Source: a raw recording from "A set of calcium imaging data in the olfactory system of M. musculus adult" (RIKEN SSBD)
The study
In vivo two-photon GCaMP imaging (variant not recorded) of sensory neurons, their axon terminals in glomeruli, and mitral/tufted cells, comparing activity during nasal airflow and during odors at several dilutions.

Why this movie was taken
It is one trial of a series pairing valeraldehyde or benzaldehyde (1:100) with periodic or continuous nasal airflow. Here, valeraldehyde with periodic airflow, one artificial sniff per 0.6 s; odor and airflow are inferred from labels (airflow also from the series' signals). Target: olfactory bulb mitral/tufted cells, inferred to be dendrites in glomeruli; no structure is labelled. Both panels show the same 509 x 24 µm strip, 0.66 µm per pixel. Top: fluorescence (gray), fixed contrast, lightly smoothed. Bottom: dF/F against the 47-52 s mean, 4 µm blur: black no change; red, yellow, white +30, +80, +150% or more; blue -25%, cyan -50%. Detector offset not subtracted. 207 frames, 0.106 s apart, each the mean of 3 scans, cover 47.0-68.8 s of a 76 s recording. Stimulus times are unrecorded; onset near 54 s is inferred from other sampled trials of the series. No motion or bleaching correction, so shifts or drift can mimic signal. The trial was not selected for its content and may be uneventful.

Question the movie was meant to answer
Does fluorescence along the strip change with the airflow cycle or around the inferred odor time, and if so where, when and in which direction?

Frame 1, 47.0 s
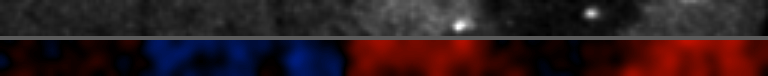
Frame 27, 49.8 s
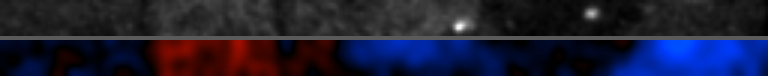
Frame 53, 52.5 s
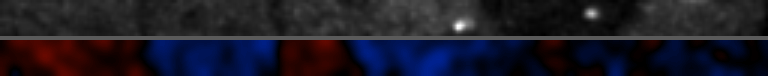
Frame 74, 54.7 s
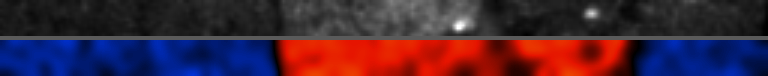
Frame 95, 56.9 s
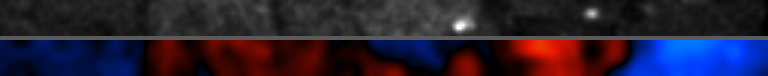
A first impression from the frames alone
Odor seems to rescale airflow pulses in opposite directions while leaving troughs nearly fixed. Frames and measured notes: in the first patch peaks go from about 30% to 40-48% above mean during the odor. In the patch beyond they go from about 25% above to about 10% below. Both keep troughs near 20-30% below, and both return to pre-odor peaks within about a sniff of 60.7 s. One compact reading is gain control of the same sniff pulse, up in one glomerulus and down in the other, instead of added or subtracted tonic activity (inference). A fluorescence floor could mimic fixed troughs.

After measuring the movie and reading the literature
Odor shrinks one patch's airflow pulse, slightly raises another's
When valeraldehyde is added to rhythmic air puffs in a mouse's nose, one patch of the olfactory bulb loses about 60% of its pulse in 10 of 10 odor cycles in each of two trials, while another patch pulses slightly higher, and the two changes do not look like one pulse simply turned down and up.

What is untested comes first. The movie has no flow trace, no blank odor-valve trial and no recording from sensory terminals, so neither the cause nor the site of the changes can be settled. The results come from one strip in one animal.

With rhythmic nasal air, two patches of mitral/tufted signal pulse every 0.6 s. The first reader reported that valeraldehyde raises the pulse in one patch and lowers it in the other with troughs almost fixed, and proposed gain control of one airflow pulse.

The observation is real, but uneven. In the patch beyond the gap (P2), the peak lies below every peak before and after odor in 10 of 10 odor cycles in each of two trials. Its slope on the pre-odor pulse is 0.38 and 0.37, with the trough down 1.3 and 1.2 units. In the first patch (P1) the late-odor slope is 1.17 and 1.11, but peaks exceed both pre- and post-odor peaks in 9 of 10 cycles in one trial and only 4 of 10 in the other; drift contributes there. P1 also overshoots and undershoots before settling. The troughs are not a floor, because benzaldehyde drives both patches well below them. In the two benzaldehyde/periodic trials the pattern is absent: P2 rises.

An additive tonic shift is excluded. A slope describes P1 best and explains most of P2. As a mechanism, however, gain on a single airflow pulse is doubtful. Under continuous air, in one trial, valeraldehyde alone raises P1 to 3.8 times baseline. Simple addition would give a peak of 143-155 against 85-86 observed, so odor and airflow drive combine strongly sub-additively; cross-movie scaling is approximate, and an indicator ceiling may contribute.

P2 does not keep its shape. Half-height width rises from 285 to 350 ms and from 296 to 348 ms, outside all 17 matched no-odor windows in each trial. I first read this as suppression that cuts the peak. Further tests weaken that: a term from the late-pulsing neighbouring patch matches the free waveform in one trial, though less so in the other and not across nine cycles; and P2 also broadens when benzaldehyde excites it. A scaled-down airflow pulse plus a late odor component, or some stray light, remains possible. None of this explains away the 60% loss.

The record holds no paper text. The probable source, Iwata et al. 2017, could not be opened and may plot these trials. The nearest opened paper, PMC6597857, already shows inhalation-linked excitation and suppression in this cell class. What remains is a quantified new case, pending that source. Decisive tests are blank-valve trials, a flow record, several dilutions and imaging of sensory terminals.

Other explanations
(a) One multiplicative gain on the same pulse, up in P1, down in P2 (first reader). For: in P1 slope+offset is the best cross-validated model (RMSE 1.31; 1.28), beating even a free waveform (2.29; 1.96), with width unchanged. Slope accounts for most of P2 also (RMSE 1.31; 1.41 against 6.8; 7.3 for an additive shift). Against: P1 is strongly odor-driven alone, its early cycles go up then down, and P2 broadens. About 0.15-0.2 as the mechanism; fair as a compact description. 
(b) Additive tonic shift alone: rejected, <0.02. 
(c) Detector or indicator floor: rejected, <0.03. 
(d) P2 as scaled-down airflow pulse plus a late odor-locked component, either its own or light from the adjacent gap patch, which pulses late. For: adding the gap signal matches the free waveform in 118 late odor (0.75 v 0.76); broadening also occurs when benzaldehyde excites P2 (FWHM 296 to 319, 295 to 322 ms; W80 154 to 201, 154 to 197 ms), so it is not specific to suppression; in 119 W80 falls away from the gap (253 to 207 ms). Against: in 119 the gain is small (1.28 v 1.42; free 0.93), over all nine whole cycles it does not help (2.19 v 2.11; 1.88 v 1.81), required coefficients differ (0.65, 0.36), and P2's far side is broadened in both trials. About 0.4 for the broadening; it does not explain the 60% loss. 
(e) Static indicator non-linearity: a monotone map improves on slope+offset (1.05 v 1.32; 1.19 v 1.42) but is worse than free (0.76; 0.93); may explain part of the width. 
(f) Adding P1's waveform predicts P2 better than slope+offset (1.07 v 1.32; 1.01 v 1.42) and is the best of the five models over nine cycles (1.60; 1.27). This may reflect cross-patch interaction or a shared odor waveform; not separated. 
(g) Indicator ceiling in P1: about 0.2 as a contributor to sub-additivity. 
(h) Valve changes flow: period and simultaneous opposite changes argue against a sole cause; untested. 
(i) Motion, drift, bleaching: rejected for P2; drift contributes to P1 in 119.

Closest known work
Nearest opened: PMC6597857 (passages), artificial inhalation and GCaMP in mitral/tufted cells, with inhalation-linked excitation and phasic suppression by odor and by clean air. Same: cell class, method, both signs of response. Different: 0.25 Hz inhalation, clean-air responses rare, no regression of odor-period on clean-air pulses in the passages read. 
PMC8059884 (passages): diverse and suppressive multi-inhalation responses; suppression usually with reduced glutamate, possibly receptor-level inhibition. Different measure; mechanism lead for P2. 
PMC8578712 (passages): suppressed mitral/tufted glomeruli survive a GABA-B blocker. Mechanism lead. 
PMC7335155 (passages): sub-additive odor mixtures in sensory neurons; odor with odor, not with airflow. 
PMC13116878 (passages): cites Iwata 2017 for airflow responses in about 50% of sensory and 80% of mitral glomeruli. 
PMC7378796 (passages): sniff-locked GCaMP signals. 
PMC3027679 (passages): flow rate reshapes rat mitral/tufted odor responses. 
PMC11908152 (opening only): glomerular normalisation model. PMC8691435 (opening only): superposed odor and air codes in honey bee. 
Left as new, subject to Iwata 2017: the measured slope, offset and width of odor-period against clean-air pulses in two patches of one strip.

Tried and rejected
Models compared: additive shift, pure slope, slope+offset, with lag, free waveform; static monotone map, gap-bleed and P1 terms. Withdrawn: 'peak-selective flattening' as an established effect, because gap signal matches it in 118 and broadening also occurs with benzaldehyde. The free waveform's advantage in P2 holds for the 5 late odor cycles; over nine cycles it beats slope+offset (1.78 v 2.11; 1.49 v 1.81) but not the model with P1 added.
Raw-data handling: each frame is the mean of 3 scans (0.106 s), which smooths peaks but equally with and without odor; 17 matched-length no-odor windows bound the effect of short sampling on width. The gray panel, not the dF/F panel, was measured, so the 47-52 s baseline cannot create the effect. Light smoothing and 8-bit compression cannot produce a 60% fall but could spread light between patches. The excerpt (47.0-68.8 s of 76 s) includes pre- and post-odor periods; trials were not averaged.
A first fold with a wrong period for 112 and 114-116 is not used. Absolute detector offset is not recoverable: display offset terms vary by patch. A constant offset does not alter slopes, but ratios such as 3.78x baseline depend on it. Cross-movie scale (1.36-1.53) is approximate. Other dilutions and flow rates were not offered.

